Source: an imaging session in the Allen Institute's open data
# Motor cortex cells take turns while a nearly silent neuron collects the rewards

This mouse was supposed to earn water by driving one neuron in its motor cortex. It was rewarded on 102 of 103 trials, which looks like mastery. Yet the chosen neuron showed almost no sign of firing. Imaging noise moved the water spout most of the way, so the animal was in effect waiting for a drink that needed no help from that neuron.

The cortex around that neuron was far from steady. One group of cells was active while the spout approached, and another took over when the mouse drank. That alternation lasted the whole session, but many of the cells carrying it changed. Single cells switched on for a few minutes and then fell quiet, and within about ten minutes the busiest cells were largely different ones. A handful of latecomers had been active before the task began and had then gone silent. They came back in the last third of the session, when the mouse's licking had slackened.

## The circuit and the task

Layer 2/3 of motor cortex combines input from sensory cortex, thalamus and other frontal areas, and passes it to the deeper cells that send commands to the brainstem and spinal cord. A brain-computer interface lets an experimenter decide which of its cells matters. The fluorescence of one "conditioned neuron" sets the speed of a motorised spout. Each trial starts with the spout withdrawing and a tone sounding, and the mouse has 10 seconds to bring the spout back. Once it has arrived, a lick releases water. In a preprint on this task, the conditioned neuron roughly doubled its activity within 40 trials while most other cells changed little (Daie and colleagues, bioRxiv 2026, PMC12991118).

Here a wild-type female, nearly five months old, was imaged 150 micrometres deep in primary motor cortex, in upper layer 2/3. The task lasted 16.5 minutes, with 51 seconds of rest recorded before it and about two and a half minutes after. The calcium indicator presumably came from injections made 14 weeks earlier. Neither the indicator nor the labelled cell type is recorded, and nor is the mouse's training history. She sat head-fixed in a tube, so there is no running to relate to the cells, and tongue contacts with the spout are the only measure of movement available.

The field held 176 usable cells. A "transient" below means a sharp rise of at least 25% in a cell's brightness, probably a burst of spikes. Sixty-six cells produced ten or more during the task, and these are called the active cells. All measurements come from this one session in one mouse.

## 1. The conditioned neuron added almost nothing

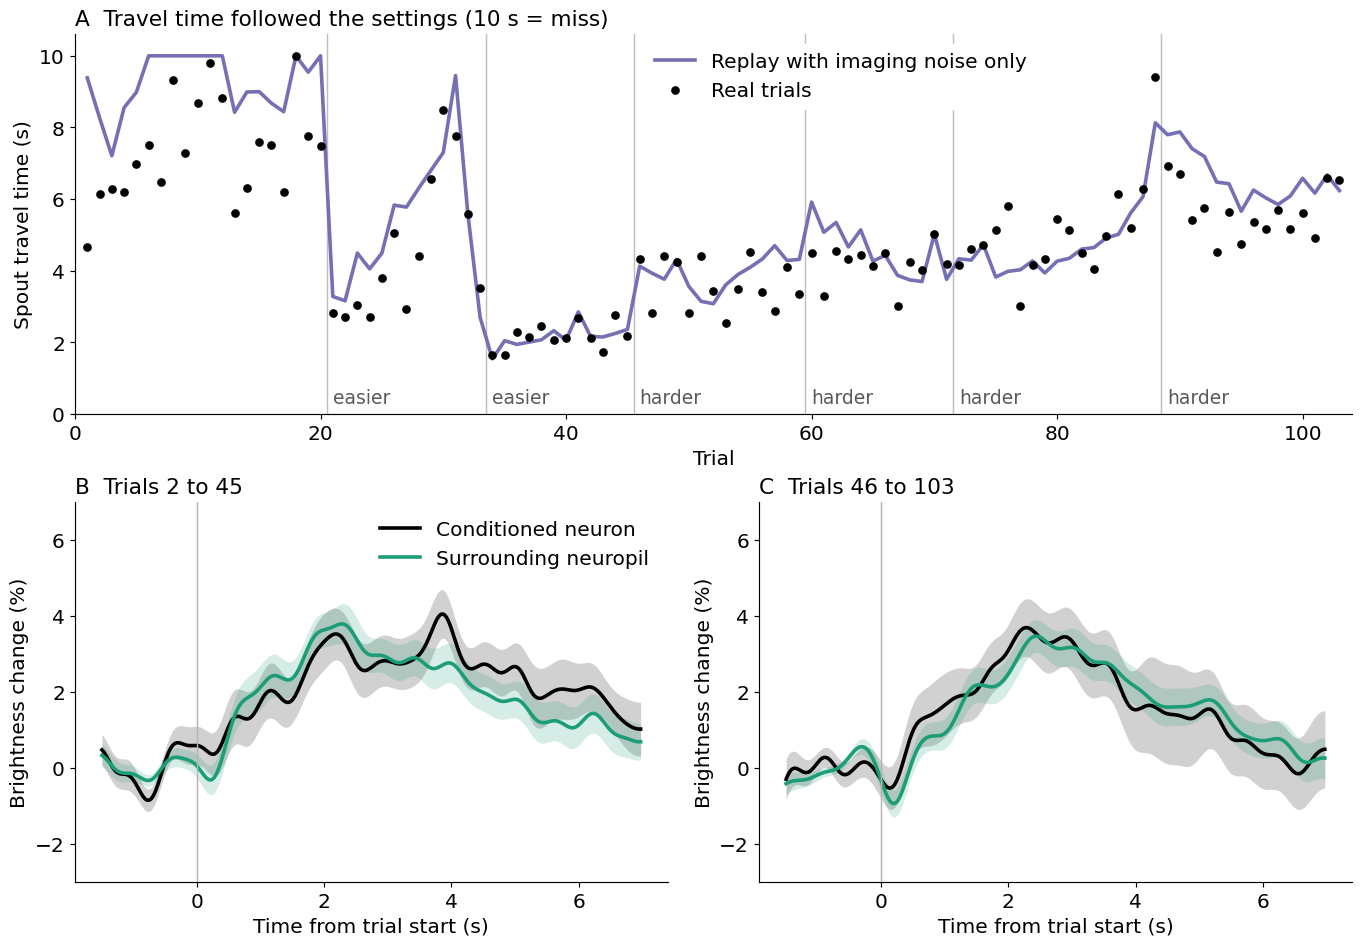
The conditioned neuron could fire strongly. During the first rest it brightened once by about 90%. In the task it produced just one large transient, about 50%, on trial 93.

Its signal did rise slightly as the spout approached, by 2.5% in trials 2 to 45 and by 2.7% in the later trials. But the surrounding neuropil, the mesh of axons and dendrites between cell bodies, rose by the same amount: 2.7% and 2.4%. So did neuropil across the whole field. The neuron's excess over its surroundings was indistinguishable from zero and did not grow (p = 0.5). Its signal did become more variable late in the session, but so did other patches of tissue monitored in the same way.

The spout moved because its controller reacted to single images, and the signal flickered by about 11% from one image to the next. Upward flickers that crossed the threshold advanced the spout, while downward ones never pulled it back. A reconstruction of the controller predicted the real travel times closely (correlation 0.96), including the one miss. Given only noise on top of the between-trial brightness, it still succeeded on 91% of trials. Given the real signal with the flicker smoothed away, it succeeded on 7%.

Travel time therefore mainly followed the controller's settings, which were first eased and then tightened, along with slow drifts in baseline brightness. It went from a median of 7.4 seconds in the first 20 trials to 2.2 seconds in trials 35 to 45, and back to 5.6 seconds at the end. The small rise shared with the neuropil did help. Noise alone would have won only 55% of the first 20 trials, and in trials 46 to 103 the real signal was about 12% faster than noise.

One plausible reason that the neuron showed no learning is that reward hardly depended on it. Reinforcement needs trials on which the cell fires to turn out better than trials on which it does not. However, the patch being monitored matched none of the cells outlined afterwards, and it could have slipped partly off the neuron.

## 2. Approach cells and drinking cells alternate

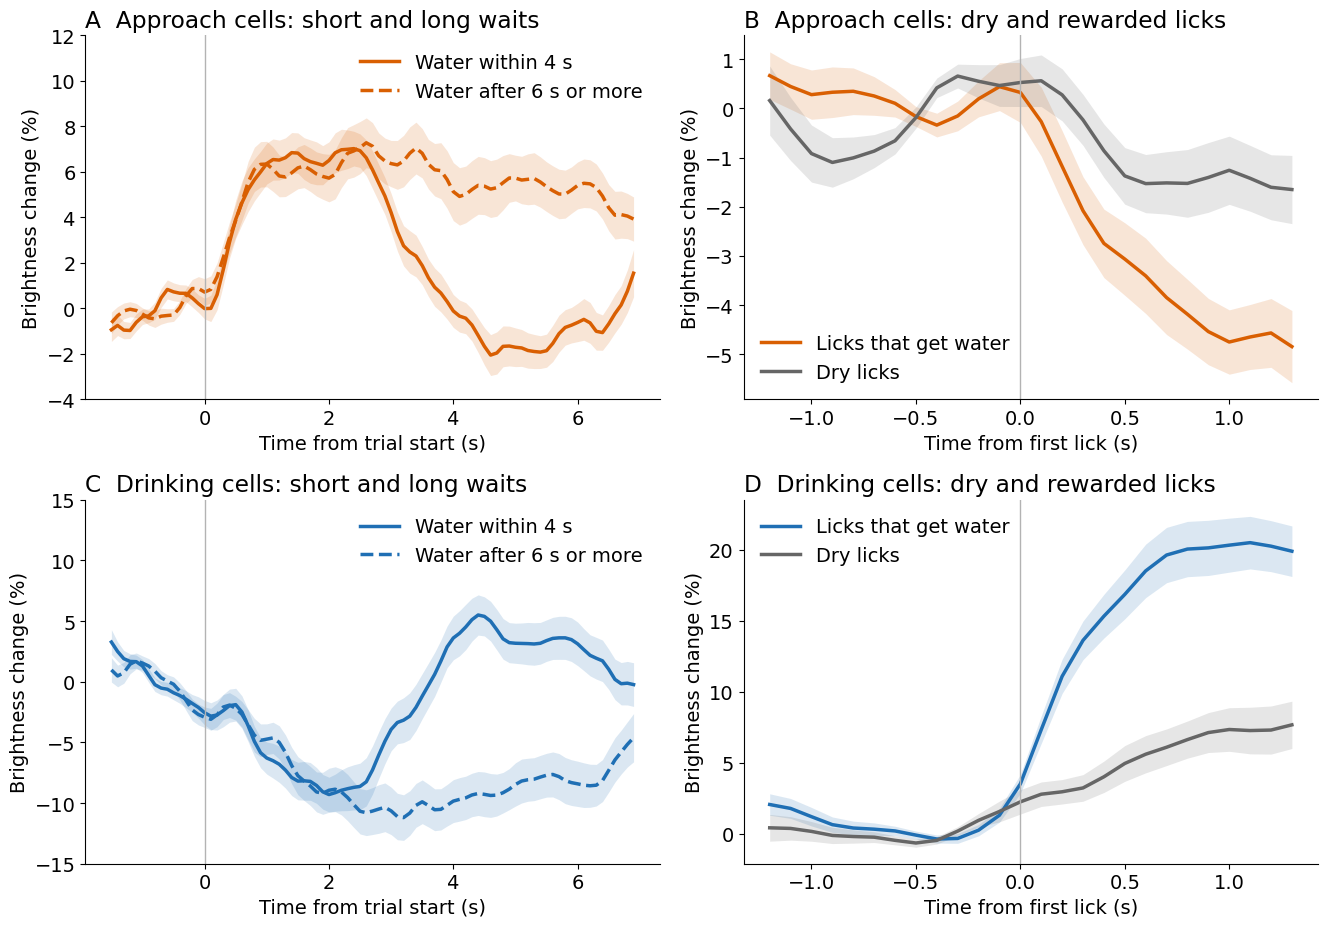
Much of the remaining circuit followed the trial. Brightness was tied to trial phase in 43 of the 66 active cells (p < 0.01), but also in about four in ten nearly silent cells, so tissue movement or stray neuropil light probably inflates that count. Judged only by sharp rises, a test that almost no silent cell passed, 29 active cells were tuned. Ten peaked just after the trial started, seven during the approach, 11 in the two seconds after water and one between trials. The link was loose: trial phase accounted for only about 2% of a typical tuned cell's moment-to-moment variation, noise included.

The clearest division was between waiting and drinking. Twenty-three "approach cells" were significantly brighter while the spout travelled than after the water came, and 13 "drinking cells" did the reverse. The drinking cells changed about twice as much, by a median of 9% against 4%, while the nearly silent cells that followed the trial changed by about 2%. These averages include the many trials on which a given cell was silent.

The changing settings make a useful test, because the wait for water varied more than threefold. Approach cells rose within about a second of the trial's start, by 6 to 7% whether the wait was short or long, and stayed up for as long as it lasted. As a group they did not climb steadily towards the reward. They look more like cells holding a state, such as readiness or a posture, than cells measuring the spout's distance.

They quietened during drinking. Their transients fell from 2.5 per minute during the approach to 1.0 per minute just after water, while those of drinking cells rose from 2.9 to 6.0. Drinking cells dimmed during the approach, but their transient rate there was only a little below the 3.4 per minute seen between trials. Much of that dimming may be calcium clearing after the previous drink.

## 3. Rewarded licking switches the groups more than dry licking does

The mouse touched the spout before it reached the rewarded position on 80 of 103 trials, so some bouts of licking were dry. Dry bouts brightened the drinking cells by 7% and dimmed the approach cells by 1.4%. Bouts that brought water from the first lick moved both groups more than twice as far, by 18% and 4% (38 dry and 31 rewarded bouts, p < 0.01 for both groups).

So licking without water is enough to start the switch. Rewarded bouts held more licks, about eight in the first 1.3 seconds against five, but that does not explain their larger effect. For the same number of licks and the same stage of the session, water still brightened the drinking cells by about 12 percentage points more. This need not be a reward signal, because water also brings sensation in the mouth, swallowing and perhaps a different kind of lick. Drinking-related input might silence the approach cells through local inhibitory neurons, but that is a guess.

## 4. Cells switch on and off for minutes at a time

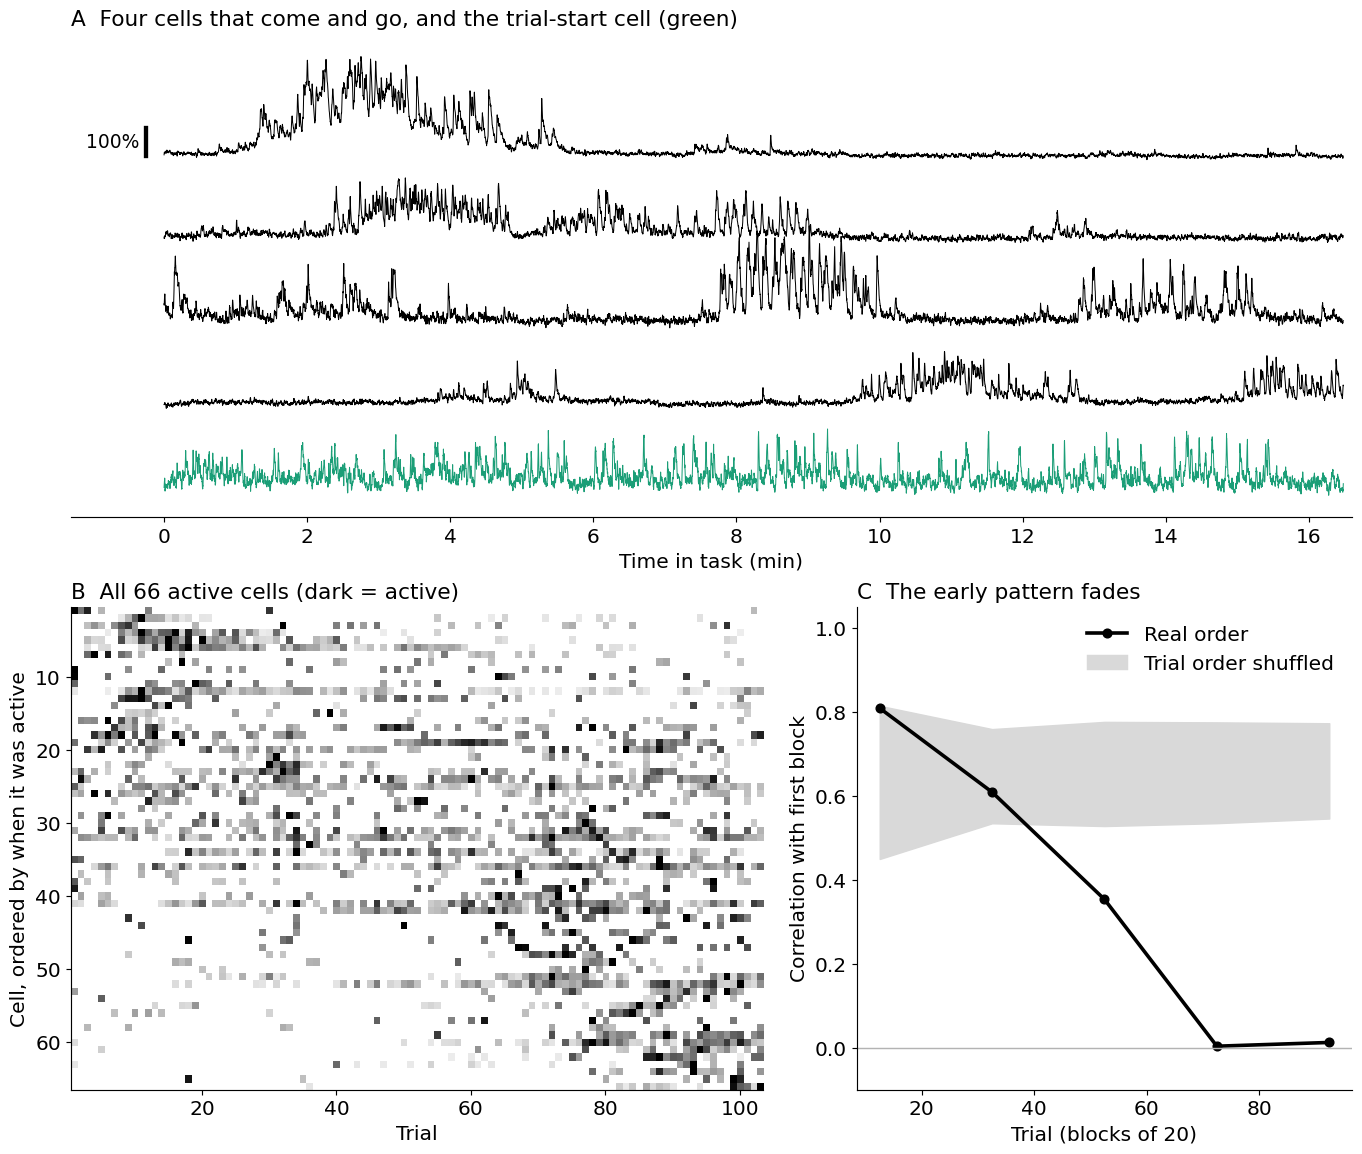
The most striking behaviour in this field was much slower than a trial. One cell, at the top of the figure, produced 46 transients between trials 8 and 32, a stretch of about four minutes, and only four in the remaining 71 trials. Others took up activity in the middle of the session or near its end. In at least 24 of the 66 active cells, the trials with transients were bunched together more than in shuffled trial orders (p < 0.01), where chance would give about one such cell. On average, a cell's tendency to stay above or below its usual level halved over five or six trials and was gone after about 17, or two to three minutes.

These episodes added up to a changed population. The pattern of which cells were more and less active was reliable within the first block of 20 trials, with a correlation of 0.81 between alternate trials. Its correlation with the next four blocks was 0.61, 0.35, 0.00 and 0.01. Only two of the ten busiest cells in the first block were still in the top ten in the fourth, nine minutes later. Across all 176 cells the correlation fell from 0.84 to 0.25, stopping short of zero because many quiet cells stayed quiet. The circuit was not fading out: about 16 of the active cells fired on each early trial and about 21 on each late one.

Cells drifting out of focus could mimic this, and the focus did jump three times from trial 85 onward. But the turnover had already happened by then. Between the first and fourth blocks the cells kept their pattern of baseline brightness (correlation 0.95), and those most sensitive to focus showed no consistent gain or loss of activity. Apparent neighbours were no more likely to switch together than other pairs. Nor did switching cluster at the changes in the controller's settings.

Two mechanisms are plausible. Each cell's excitability may wander, carrying it above and below the level at which a steady input makes it burst. Changes of this kind make ensembles drift in a network model, though over days rather than minutes (eLife 2024, PMC11076042). Alternatively, the mouse may have shifted among postures and small movements, each with its own cells. In visual cortex, changing behaviour accounts for a significant share of apparent drift (eLife 2022, PMC9481246), and motor cortex may well be as sensitive. This session cannot separate the two.

## 5. Cells keep their place in the trial

How much a cell fired changed far more than when in the trial it fired. The earlier and later halves of a cell's activity lay a median of 42 trials apart, yet their profiles across the trial had a median correlation of 0.60. Profiles from two different cells correlated at 0.06.

The population's message also survived, though it weakened. A weighted sum of the cells, fitted only to the first 20-trial block, ranked an approach period above a post-water period 98% of the time on held-out trials from that block. In the last block it still did so 93% of the time, but the gap between its two answers had shrunk to about 40% of its original size. A downstream cell with fixed synapses could in principle have kept telling waiting from drinking, on a fainter signal.

This limits how far the turnover should be taken. Some cells stayed active for most of the session, and cells that weakened could still contribute. One possible picture is of fairly fixed inputs that set each cell's timing, with a slower process setting its gain. Whatever the cause, large changes in single motor cortex cells occurred over minutes with no detectable learning in the conditioned neuron.

## 6. A few cells active at rest go quiet, then return

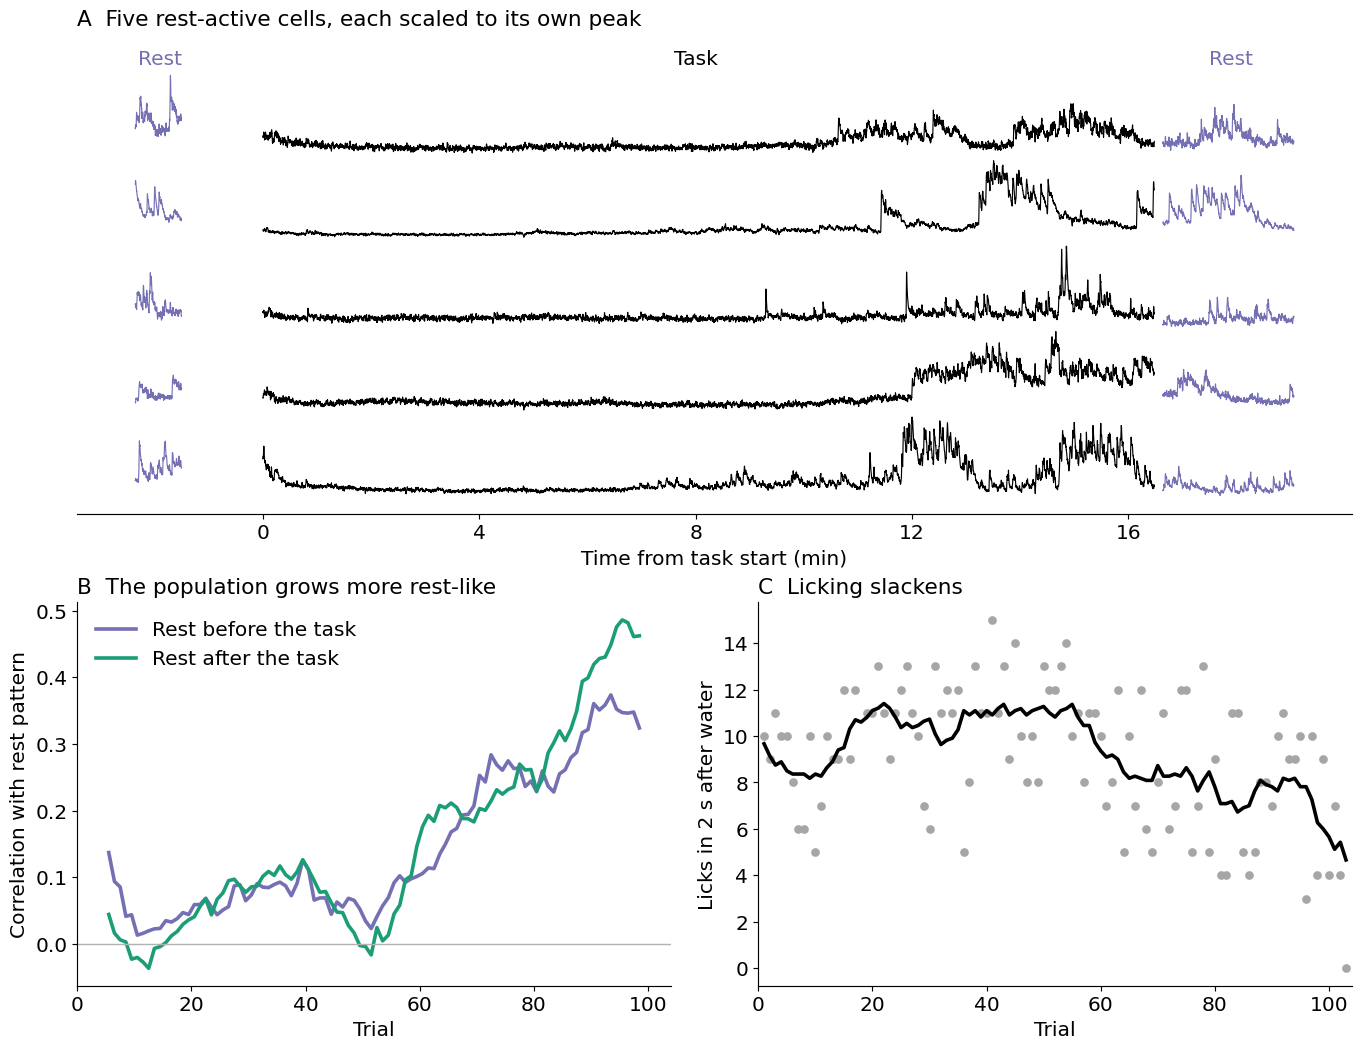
Part of the turnover seemed to have a direction. Thirty-three cells produced at least two transients in the rest before the task, averaging 3.4 per minute. In trials 3 to 42 they averaged 1.2 per minute, and the clearest examples, shown in the figure, lay almost flat for up to ten minutes. Much of the average drop is expected in any cells picked for being active in a short window. A recovery is not, and from trial 63 onward they rose to 2.1 per minute, with 22 of the 33 increasing. Five cells supplied essentially all of the net rise, going from 0.2 to about 6 per minute, while the others together stayed near 1.5. Cells that had been silent at rest barely changed on average, from 0.8 to 0.9.

The population therefore came to resemble its earlier resting pattern a little more, with the correlation rising from 0.08 to 0.33 (p = 0.005). The rise began around trial 60, well before the focus jumped. The population also grew more like the later rest, but closeness in time would produce that anyway.

Behaviour changed at about the same point. Licks in the two seconds after water fell from 10.2 before trial 63 to 7.5 afterwards. The mouse left the arrived spout waiting for more than a second on 7 of the last 15 trials, against once in trials 2 to 88.

One guess is that thirst and engagement hold a few resting cells down, through inhibition or neuromodulators, and release them as the animal is sated. The evidence is only suggestive. This was a single slow change, and licking was also weak for a while early on without any return of the resting pattern. Compared cell by cell, the late increase in rest-active cells was not significantly greater than in other cells that fired (p = 0.11).

The first rest was also unlike the task in other ways. Its focus appears to have differed, and the neuropil across the field was brighter. By 20 seconds into the task it had dimmed by about a fifth, and it did not recover even in the later rest. The cause could be optical or physiological. Either way, the conditioned neuron gave its largest transient under conditions that had ended by the time it was asked to perform.

## 7. Two unusual cells

One cell, green in the third figure, marked the start of trials from the beginning of the session to near its end. It brightened by more than 20% on 73% of trials, against 18% of randomly chosen moments. Its average response peaked at 66%, the largest trial-locked swing among the tuned active cells, and reached half of that peak about 0.2 seconds after the tone. The spout withdrew just before the tone, so either event, or a startle, could be its trigger. Its steadiness might reflect a strong sensory input that clears threshold regardless of slow changes in gain.

The opposite extreme is the third cell in the same figure. After some early activity it was virtually silent for 15 trials, then fired on every one of the next 17, swinging by about 100% between approach and drinking. It then fell nearly silent for 17 trials before returning on 12 of the following 14, again preferring the time after water. Its baseline brightness was the same, within about 3%, in the two silent stretches. Recorded for two minutes, it would have seemed either one of the most dependable drinking cells in the field or a cell with no interest in the task.

Such extremes deserve one last caution. Calcium indicators can disturb the channels of the cells that express them (Nature Communications 2018, PMC5904127), and a few cells here had transients that took more than three seconds to fall by half, against a typical 1.1 seconds. The early activity pattern also faded among the faster half of the active cells, so the slow cells do not explain it. Whether unlabelled cortex takes turns as sharply as this remains open.

